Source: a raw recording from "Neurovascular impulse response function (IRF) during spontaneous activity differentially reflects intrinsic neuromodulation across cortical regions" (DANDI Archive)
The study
The authors use widefield imaging through cranial windows over the dorsal cortex of awake, head-fixed mice to ask how spontaneous neuronal activity, haemoglobin changes and release of neuromodulators relate, while tracking pupil, whisking and body movement. Single cells are not resolved.

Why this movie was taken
One of many resting-state recordings; nobody chose it for what it shows. Female Thy1-jRGECO1a mouse with GRAB-NE sensor and EEG electrodes; both hemispheres, anterior up; no stimulus or drug stated. Left: neuronal calcium (jRGECO1a, -6.0 to +12.4% dF/F). Middle: norepinephrine (GRAB-NE, ±3.0% dF/F). Right: total haemoglobin, i.e. blood volume (-2.0 to +3.0 uM). Grey is each pixel's clip median, brighter is more; outside the exposed cortex is black. The clip is a 54 s excerpt of a 10 Hz recording, 181 frames 0.3 s apart; middle and right panels have every other frame interpolated. Fluorescence was corrected for haemoglobin absorption, but vessel artefacts can remain; motion and bleaching were not corrected. Spatial scale not recorded. Pupil (recording median 28% of eye diameter) was 36-50% for the first 18 s, peaking at 10-12 s, then 25-28% from 26 s; whisking stayed low, with intermittent body movement.

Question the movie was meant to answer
How do calcium, norepinephrine and blood volume vary across the cortex at rest, and does their relation change with arousal?

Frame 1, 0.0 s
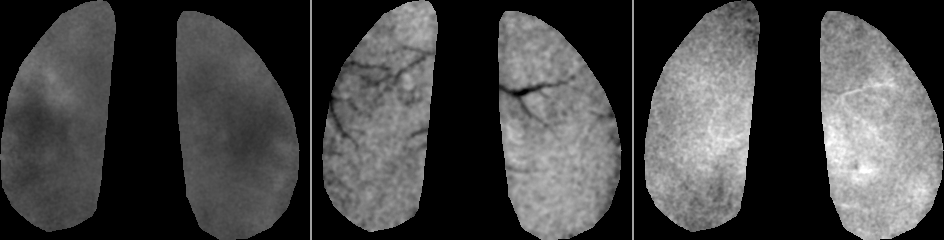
The dorsal cortex of an awake mouse is seen here as population activity across both hemispheres. Thy1-driven jRGECO1a reports calcium in excitatory, mainly pyramidal, neurons, including their superficial dendrites. GRAB-NE reports norepinephrine, known from other work to come from locus coeruleus axons that branch widely over cortex. Total haemoglobin reports blood volume, set largely by arteriolar diameter. Local activity normally dilates arterioles within about a second or two, whereas norepinephrine can constrict them, so the recording tests how neural and arousal signals share control of blood volume as the pupil changes.

The animal starts in a relatively aroused state, its pupil above the recording median. Neurons are near their clip-median activity, with a weakly active patch in left anterolateral, probably somatomotor, cortex and quieter lateral territories in both hemispheres. Norepinephrine is fairly even and near to slightly above its median. Blood volume is already raised across much of cortex, most in medial and posterior regions, but low at the left frontal pole, so it does not simply mirror present calcium; it may reflect earlier activity. A right-hemisphere vessel with raised haemoglobin is dark in GRAB-NE, suggesting residual absorption rather than local norepinephrine loss.

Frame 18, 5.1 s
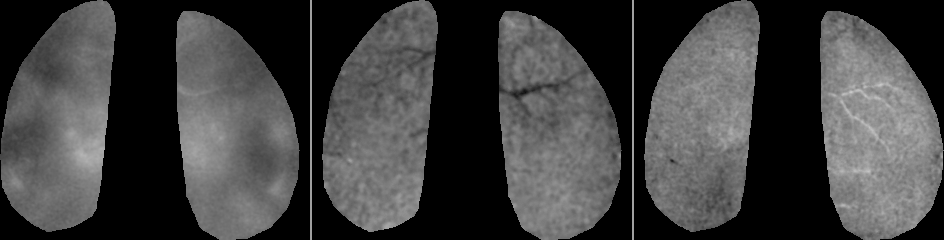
Cortical networks are switching rapidly, with matching territories in the two hemispheres rising and falling together. Pyramidal-neuron calcium first rises in posterolateral cortex on both sides, dips, and rises again by 3.3 s in lateral, probably somatosensory, cortex. By 5.1 s the lateral territories are mostly quieter and activity has moved to posteromedial, probably parietal–retrosplenial, cortex. This symmetry suggests callosal coupling or shared subcortical drive.

Blood volume changes more slowly. The raised medial and posterior haemoglobin fades toward its median and the low left frontal pole refills, so the map becomes more even. The earlier excess was probably relaxing after activity before the clip. Right lateral cortex gains slightly after 2.4 s, perhaps a delayed response to the lateral bursts, whereas the new medial activity has no matching rise yet.

GRAB-NE is lower than at the start but fluctuates almost as much between samples, so no clear norepinephrine surge accompanies the large pupil. Pial-vessel flicker may be pulsation or motion rather than dilation.

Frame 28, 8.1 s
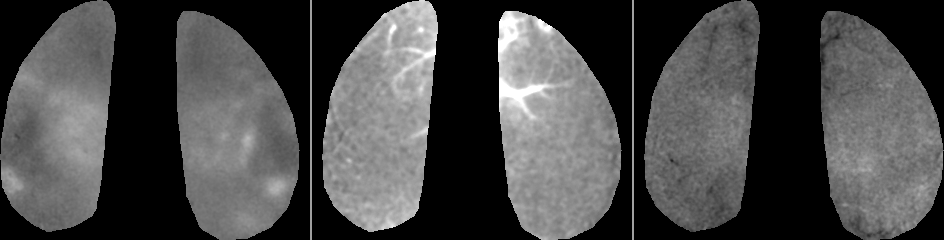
Shared vascular tone swells and relaxes while cortical networks keep switching. Blood volume climbs to about 6.0–6.6 s, clearest medially and across the right hemisphere, about a second after the 5.1 s posteromedial calcium burst, plausibly as delayed dilation. It then relaxes across both hemispheres by 8.1 s.

GRAB-NE, below its median from 5.4 to 6.6 s, brightens by about 1% over both hemispheres between 7.2 and 7.8 s. Diffuse locus coeruleus release, as body movement increases, could do this. However, blood volume was already falling, and the large vessels, which should not carry the sensor signal, flip from dark to bright, so reduced absorption or motion is equally plausible. In another mouse, a mutant sensor that cannot respond to norepinephrine also makes whole-cortex steps of this size. The vascular fall therefore cannot be credited to norepinephrine-driven constriction.

Pyramidal neurons drop the medial burst by 5.7 s, show paired anterolateral foci at 5.7 and 6.6 s, then reactivate posteromedial and posterolateral territories while blood volume falls, so calcium and blood volume diverge at this moment.

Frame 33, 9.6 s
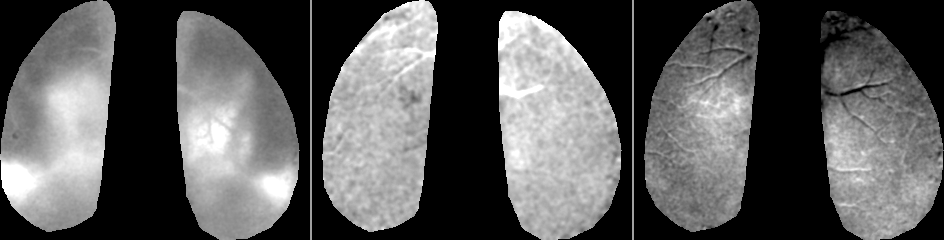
Cortex enters a much stronger active state as the pupil nears its peak and body movement is at its highest. Pyramidal neurons ignite first and hardest in left central, probably somatomotor, cortex, where foci at 8.4 s build to an intense burst at 9.0 s that is sustained through 9.6 s. Right central cortex reaches only about half that level at 9.0 s, then strengthens more posteromedially, so callosal coupling or shared drive does not enforce strict symmetry. Posterolateral territories fire on both sides from 8.7 s and are strongest at 9.6 s, rising with the medial cortex as if part of the same network.

GRAB-NE dips by 9.0 s, then rises over both hemispheres by 9.6 s. Diffuse locus coeruleus release is plausible. Absorption alone is unlikely, because the sensor brightens even across medial cortex where haemoglobin is rising, but brain motion remains possible; a small dark left medial patch probably is absorption.

Blood volume recovers medially and posteriorly, partly overlapping the calcium bursts, as early functional dilation would predict, while the frontal poles stay low. Paired bright and dark vessel edges suggest motion rather than dilation.

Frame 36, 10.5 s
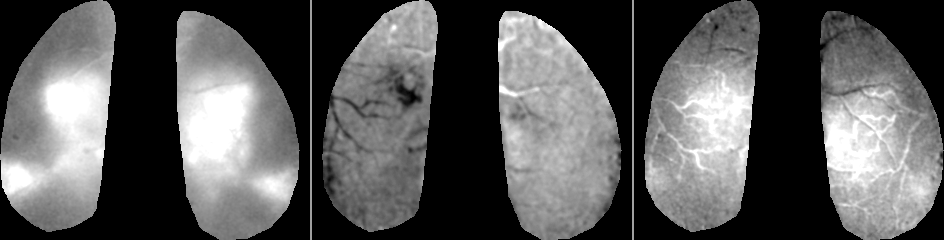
The cortex is now showing functional hyperaemia, in which active tissue draws in extra blood. Pyramidal neurons fire in repeated bursts in central and medial, probably somatomotor to parietal, cortex: both sides are intense at 9.9 s, dip at 10.2 s, most on the left, then recover by 10.5 s. The posterolateral territories dip and recover with them, which suggests a shared drive.

Blood volume climbs steadily over these active regions while the frontal poles stay low, as expected if vessels integrate activity over about a second, although its coarser sampling would hide any response to single bursts. Branching surface vessels gain haemoglobin progressively; their entry from the lateral edge suggests middle cerebral artery branches dilating, beyond the earlier motion-like edges.

The same left vessels darken in GRAB-NE, so absorption is leaking through. The sensor falls over both hemispheres, about twice as much on the left although the right fills at least as strongly. That mismatch argues against a uniform norepinephrine drop or simple absorption, and weakens 9.6 s as the onset of a sustained surge.

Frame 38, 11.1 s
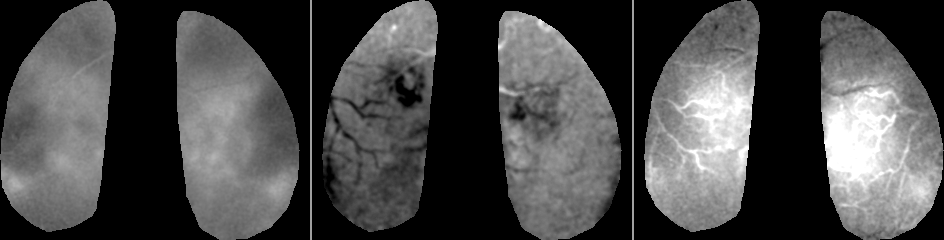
Pyramidal neurons wind down their burst almost together in both hemispheres, while the hyperaemia it probably helped recruit persists. At 10.8 s central calcium has shrunk to smaller intense foci on each side. By 11.1 s it has fallen by about two thirds but is still 4–5% above its median in central and medial cortex, with similar posterolateral activity and lateral territories near their median. So large a fall within 0.3 s suggests that firing dropped sharply, perhaps through shared loss of drive or recurrent inhibition, but not that it stopped.

Blood volume stays high medially on the left and fills further on the right, as expected if dilation outlasts spiking. Feeding branches remain haemoglobin-rich and the frontal poles low.

GRAB-NE shows no global surge although the pupil is at its peak. The left medial dark patch expands and a similar one grows on the right, both inside blood-filled cortex, favouring residual absorption over local norepinephrine loss. The match is incomplete, since the fullest right posteromedial tissue darkens little.

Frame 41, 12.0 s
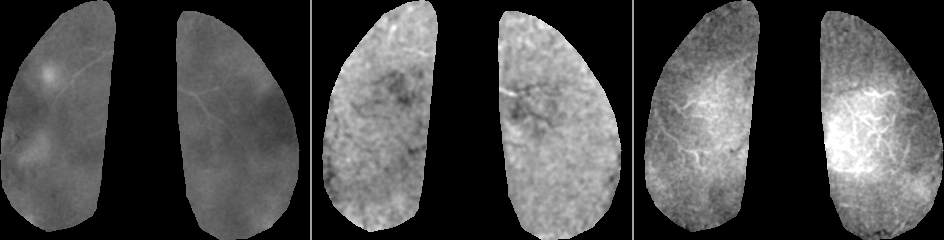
Pyramidal neurons finish leaving their shared active state, and small, one-sided activity replaces it. Calcium persists centrally and medially through 11.4 s, with a brief left central revival, then falls across both hemispheres by 11.7 s. By 12.0 s two compact foci light up in left anterolateral and more posterior lateral cortex, probably somatomotor and somatosensory, with no clear right partners, suggesting locally driven activity.

Hyperaemia begins to subside as drive ends: blood volume falls across the left hemisphere and its feeding branches fade, while right posteromedial cortex stays full, perhaps because its dilation recruited more blood.

GRAB-NE dips further on both sides at 11.4 s, more on the still-filling right, then rises across both hemispheres by 12.0 s. Fading vessel shadows show that reduced absorption contributes, but brightening over still-filled right cortex leaves room for some real norepinephrine release late in the pupil peak. Earlier rises were not sustained, so this remains provisional.

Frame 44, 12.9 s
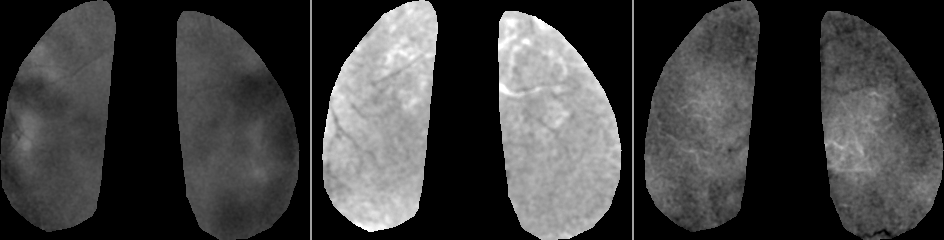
The hyperaemia collapses before GRAB-NE clearly rises, so the dilated vessels are probably relaxing after the burst rather than first being constricted by norepinephrine. Medial blood volume falls steeply on both sides from 12.0 to 12.6 s, then changes little: the left returns to near its median, while right posteromedial cortex, which held more, keeps a weak remnant and a few filled branches.

GRAB-NE changes little overall up to 12.6 s, then brightens across both hemispheres by 12.9 s. Because blood volume barely changes during that last step, and its steep fall had changed the sensor little, falling absorption alone does not explain the rise and locus coeruleus release is plausible, though motion is not excluded. Bright frontal vessels and medial patches that flip from dark to bright show leaking absorption.

Pyramidal activity stays patchy against a quieter background. Left foci fade as right posterolateral ones appear at 12.3 s; by 12.9 s left lateral, probably somatosensory, cortex fires beside a suppressed band, with only faint right partners. Norepinephrine may sharpen this contrast, but similar foci preceded its rise.

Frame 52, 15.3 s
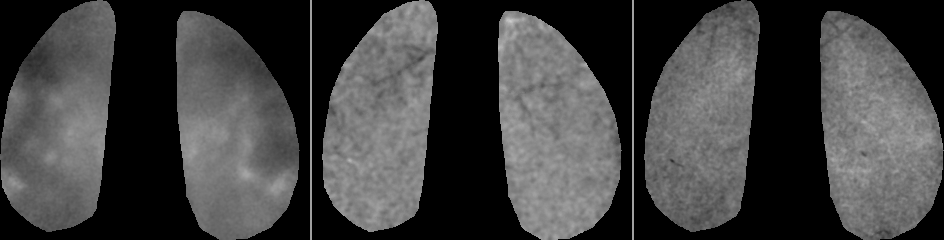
The norepinephrine rise, if real, is brief. GRAB-NE peaks across both hemispheres at 13.2 s, brightest in frontal and medial patches, falls almost to its median by 13.8 s, then rebounds to about half that height at 15.0 s before dropping again. Falling haemoglobin cannot explain the first drop, since less absorption should brighten the sensor. Clearance and reuptake may contribute, but losing nearly the whole peak in 0.6 s is fast for GRAB-NE unbinding, so motion or imperfect correction probably inflated it.

Pyramidal neurons swap sides: left anterolateral cortex fires at 13.2 s, then left lateral and anterolateral cortex plunges up to 6% below its median at 13.8 s as right lateral, probably somatosensory, cortex bursts. Such a deep one-sided lull while the pupil is still large suggests local loss of drive. The left rejoins by 14.1 s, and by 15.3 s broad medial activity appears with paired posterolateral foci, restoring symmetry.

Blood volume bottoms near 13.8 s, then refills, more on the right. This fits delayed dilation after the lateral bursts, though the wide spread suggests shared vascular drive or release from norepinephrine constriction.

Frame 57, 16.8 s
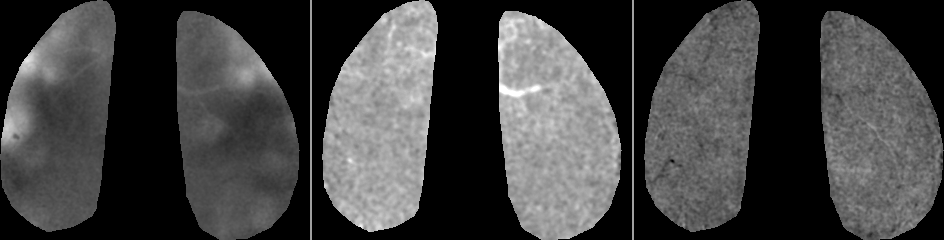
Pyramidal neurons abruptly leave the shared medial state for paired anterolateral activity, probably in somatomotor cortex. Medial calcium collapses by 15.6 s as foci ignite on both sides; these fade by 16.2 s, then return by 16.8 s, strongest in left anterolateral and lateral cortex, with quieter central territories in both hemispheres. The near-synchronous first switch favours shared drive or callosal coupling; the quiet surround may reflect inhibition or withdrawn input.

Blood volume stays raised to about 16.2 s, then falls across both hemispheres by 16.8 s. Delayed relaxation after the medial burst fits, and norepinephrine-driven constriction could add.

GRAB-NE plunges by 15.6 s, probably too fast for norepinephrine clearance and strongest around vessels, so motion or absorption likely contributes. It recovers while blood volume is still high, which absorption alone cannot explain, then exceeds its median by 16.8 s. Some diffuse release is plausible, but falling haemoglobin and a right frontal vessel, bright in GRAB-NE yet low in haemoglobin, show that its size is inflated.

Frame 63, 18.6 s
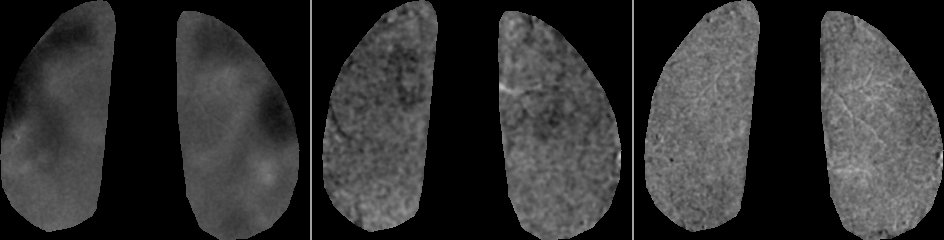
Pyramidal neurons end the anterolateral burst, and activity passes to other territories rather than stopping everywhere. Left lateral, probably somatosensory, cortex peaks at 17.1 s with weaker right-sided activity. By 17.4 s anterolateral cortex is below its median on both sides, deeper on the left, while smaller foci fire further back. Central and medial cortex brighten weakly on both sides at 17.7 s, then calcium dims almost everywhere at 18.0 s. Inhibition or lost drive may explain the handover. By 18.6 s lateral and anterolateral territories are quiet, with modest posterolateral activity.

Blood volume rebounds across both hemispheres between 17.4 and 18.0 s, then partly falls back by 18.6 s. The delay fits dilation after the burst, but slightly stronger right-sided filling does not match the left-dominant calcium, suggesting shared vascular control.

GRAB-NE drops from about 1% above its median to near it by 17.4 s while blood volume is falling too, so absorption does not explain that drop. It stays there as blood volume refills, then falls about 1% below its median by 18.6 s. Declining arousal could contribute, but the fall is probably too fast for clearance alone. Vessels that flip from bright to dark and partly back indicate motion or imperfect absorption correction.

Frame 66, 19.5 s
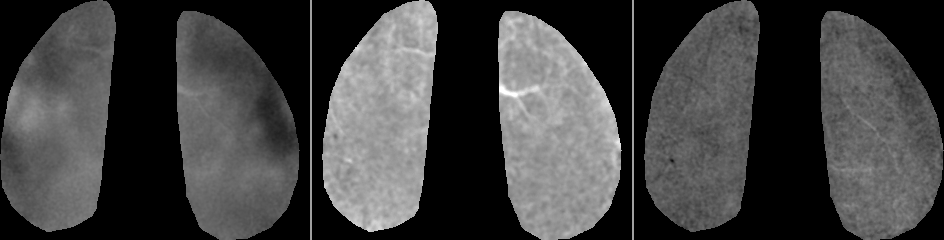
Pyramidal neurons pass a burst between matching lateral territories, probably somatosensory cortex. Right lateral and posterolateral cortex fires strongly by 18.9 s, and its activity spreads laterally and forward by 19.2 s as the left joins. By 19.5 s the right site has fallen below its median while left lateral cortex stays active and spreads toward the midline. Callosal coupling or shared drive could recruit both sides, with local inhibition perhaps ending the right burst first.

Blood volume falls across both hemispheres by 19.2 s despite this burst, then holds, leaving little time for new dilation. Earlier hyperaemia is probably relaxing.

GRAB-NE rises everywhere as blood volume falls, then further as it levels off, so some real locus coeruleus release is plausible and could add constriction. However, frontal vessels brighten most, showing that absorption or motion inflates the rise, and interpolation hides whether sensor or blood volume changed first.

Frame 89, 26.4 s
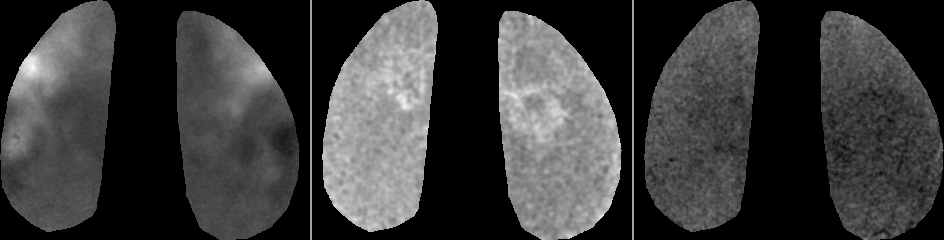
Pyramidal neurons alternate between paired and one-sided bursts, ending in a paired anterolateral, probably somatomotor, burst. Both lateral territories fire together at 20.7 s, right anterolateral cortex leads at 21.6 s, and at 22.5 s left lateral, probably somatosensory, cortex bursts to about 9% with no right partner. The cortex then quiets, and left lateral cortex dips far below its median by 23.4 s. A left central focus returns by 24.0 s. At 25.8 s anterolateral and lateral cortex fires on both sides, at 26.1 s the left lateral site burns on alone, and by 26.4 s both anterolateral sites are active, stronger on the left. Shared drive or callosal coupling is thus intermittent, and strong bursts persist as the pupil shrinks.

Blood volume has small shared rises near 20.4 and 24.6 s and lows near 21.6 and 26.4 s, the second during the final burst. Any dilation that burst evokes may still be coming.

GRAB-NE mostly moves opposite to blood volume, more clearly on the left, and is usually above its median, though not at 25.2 s. Norepinephrine-driven constriction is possible, but vessels dark in both fluorescence maps and haemoglobin-rich at 24.0 s implicate absorption.

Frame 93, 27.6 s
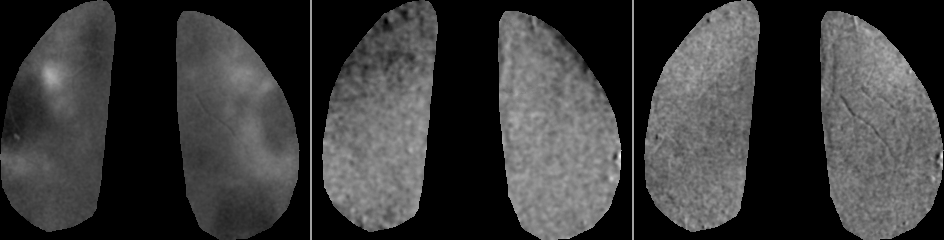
Anterior cortex probably begins functional hyperaemia. Pyramidal neurons in both anterolateral territories fire most strongly at 26.7 s, while lateral cortex just behind them is suppressed, perhaps by inhibition. The burst collapses on both sides by 27.0 s, faster than clearing calcium alone would suggest unless firing stopped sharply. A smaller left focus then returns by 27.6 s, with a weak right partner.

Blood volume rises first in frontal and anterolateral cortex by 27.0 s, then more posteriorly by 27.6 s. The early rise beside the burst fits local dilation, but the later spread suggests a shared vascular component.

GRAB-NE falls most in left anterior cortex, and its medial patches fade. Lower norepinephrine would suit the small pupil and permit dilation, but haemoglobin-rich vessels darken in the sensor, so absorption contributes. It is not the whole cause, because right anterior cortex fills at least as much yet dims less; uneven correction or motion remains possible.

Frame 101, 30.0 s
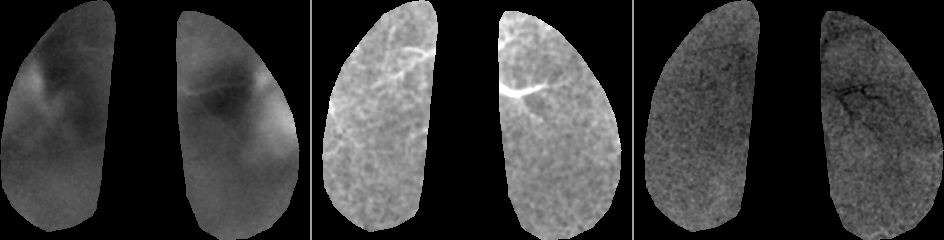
Pyramidal neurons shift from anterior to lateral activity. Left anterolateral cortex fires strongly at 27.9 s, the right matches it at 28.2 s, and both quiet by 28.5 s. Small posterolateral foci appear on both sides at 28.8 s. Left lateral, probably somatosensory, cortex starts at 29.4 s and bursts at 29.7 s while anterior cortex falls far below its median on both sides, and right lateral cortex follows by 30.0 s as the left weakens. Right led left near 19 s, so leadership alternates, as mutual callosal recruitment would allow; separate thalamic drive is also possible.

Frontal and anterolateral blood volume dips at 28.2 s, returns by 28.8 s, so the anterior hyperaemia outlasts its calcium bursts, then fades as blood volume falls across both hemispheres by 30.0 s, probably through relaxation. The new lateral bursts have had little time to dilate vessels.

GRAB-NE first dips as blood volume starts to fall, then rises diffusely by 30.0 s, so absorption alone does not set its course. The small pupil gives no support for a large norepinephrine surge. Vessels converging on the midline, probably draining veins, flip from dark to bright, inversely to haemoglobin on the right, and partly in the calcium signal too, so residual absorption or motion inflates the rise.

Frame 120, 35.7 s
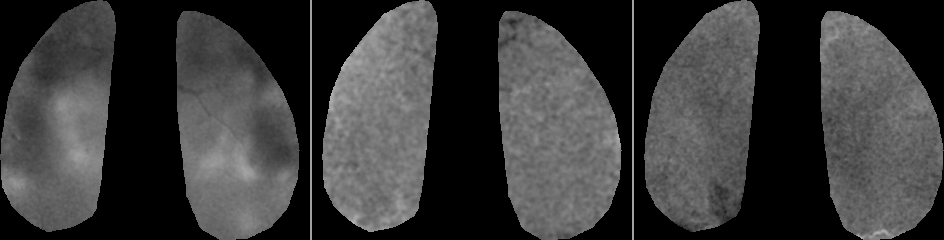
Cortex falls into repeated deep lulls between lateral bursts. Anterolateral calcium drops far below its median by 30.3 s on the left, lifts at 30.6 s while right lateral cortex bursts, and reaches its lowest on both sides at 30.9–31.2 s, with small foci still active further back. Haemoglobin stays below its median, so absorption is an unlikely cause; pyramidal neurons probably fell nearly silent there, like a local down state, though EEG would have to confirm it.

Small left central foci at 31.8 s lead into a strong left lateral, probably somatosensory, burst at 32.1 s with weaker right activity. Right lateral cortex fires at 33.3 s, anterolateral cortex dips again at 34.5 s, and both lateral sites burst at 34.8 s, the left continuing alone at 35.1 s. By 35.7 s moderate activity has moved to central and posteromedial cortex on both sides.

Blood volume refills by 33.6 s, including right lateral cortex, where earlier bursts could have driven dilation, but also frontally and on the left, suggesting shared tone. It dips again by 34.8 s, then partly recovers except in a left posteromedial patch.

GRAB-NE is not a simple mirror: it falls with blood volume near 32.4 and 34.2 s. Its vessels flip between bright and dark, so real norepinephrine change remains uncertain.

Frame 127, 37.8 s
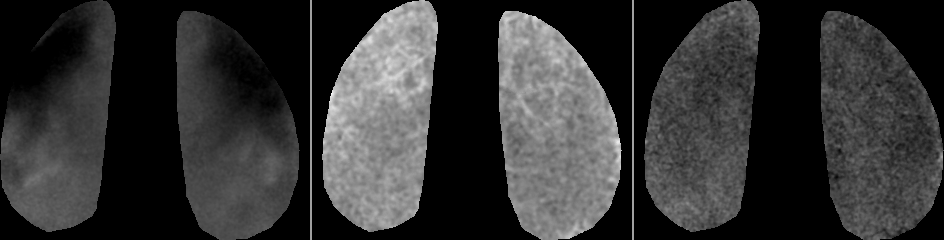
Anterolateral pyramidal neurons fall into another deep lull on both sides, repeating the 30.9 s pattern. Before it, activity hops quickly: paired lateral foci at 36.0 s, mainly left central and posterolateral cortex at 36.3 s, then central, lateral and posterolateral territories on both sides at 36.6 s. This weakens by 37.2 s. By 37.8 s anterolateral calcium is far below its median, with weak posterolateral activity remaining. Falling haemoglobin should not dim the signal, so near-silence from lost shared drive is plausible, again like a local down state.

Blood volume swells to about 1 µM above its median in medial cortex at 36.6 s, roughly a second after the 35.4–35.7 s medial activity, as delayed dilation predicts. However, frontal poles and vessels converging on the midline fill as well, and all empty within 0.6 s. Such quick filling and emptying of probable veins suggests an added pressure surge, perhaps with the body movement of this period; shifted lateral vessel edges also indicate motion.

GRAB-NE dips by over 1% at 36.0 s, then climbs to slightly above its median as haemoglobin falls. Vessels that were black lose their contrast, implicating absorption or motion, although some norepinephrine release, with constriction, remains possible.

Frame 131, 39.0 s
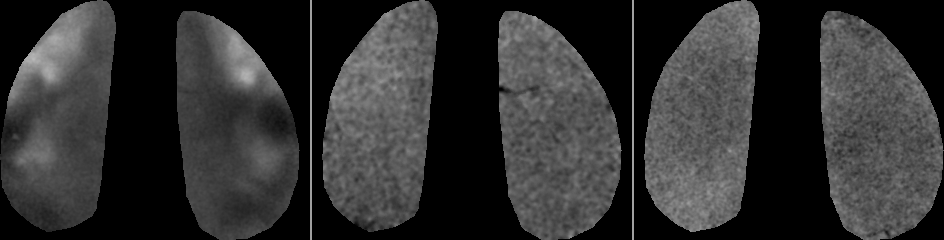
Anterolateral pyramidal neurons move from the deep lull into a strong paired burst, probably in somatomotor cortex, but not in one step. By 38.1 s lateral, probably somatosensory, cortex fires on both sides, stronger on the left, while anterior calcium recovers near its median. By 38.4 s the lateral burst has faded and anterolateral cortex has dipped again, deeper on the left. Weak lateral foci follow at 38.7 s, then both anterolateral sites ignite together by 39.0 s, with posterolateral partners and suppressed lateral cortex between them. Near-synchronous recovery fits shared drive or callosal coupling, perhaps a down-to-up-state transition.

Blood volume refills before this burst, so the burst cannot have caused it; earlier activity or shared vascular drive could have.

GRAB-NE stays high through 38.4 s as blood volume recovers, arguing against pure absorption, then falls below its median by 39.0 s with little haemoglobin change. Fast unbinding alone is unlikely, and midline-draining vessels that darken in both fluorescence maps point to motion or imperfect correction.

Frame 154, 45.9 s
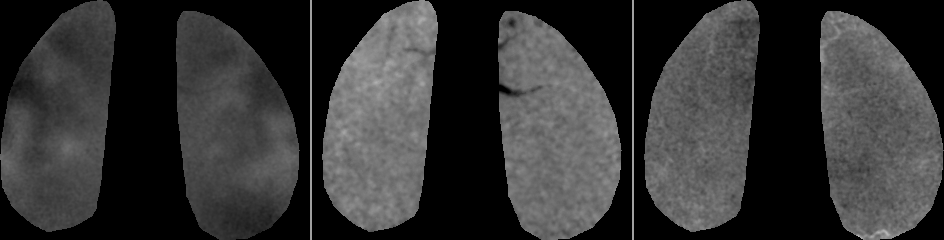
Pyramidal neurons alternate between large paired bursts and another deep lull. The anterolateral burst peaks on the left at 39.3 s, and by 39.9 s both lateral, probably somatosensory, territories fire intensely, stronger on the left. They keep firing to 40.8 s, while anterolateral cortex ahead of them falls far below its median from 40.2 s, suggesting inhibition or withdrawn drive. At 41.1–41.4 s left anterolateral and lateral calcium is at the bottom of the displayed range, with a smaller right-sided lull. Haemoglobin changes there are small, so near-silence after shared excitation, like a local down state, is plausible. Anterolateral and lateral cortex reactivates by 42.6 s, the left first; activity is centromedial and posterolateral at 43.5–45.0 s, then weakens by 45.9 s.

Blood volume is low medially during the lateral bursts, but right lateral cortex fills gradually to 41.4 s, about 1.5 s after the 39.9 s peak, as local dilation predicts. Filling is weaker on the left despite its stronger burst, so coupling is uneven.

GRAB-NE rises and falls repeatedly despite the small pupil, with no consistent inverse relation to blood volume. Its frontal vessels usually invert haemoglobin but brighten near 44.4–44.7 s without a matching haemoglobin low, suggesting motion as well as absorption, so norepinephrine release remains unproven.

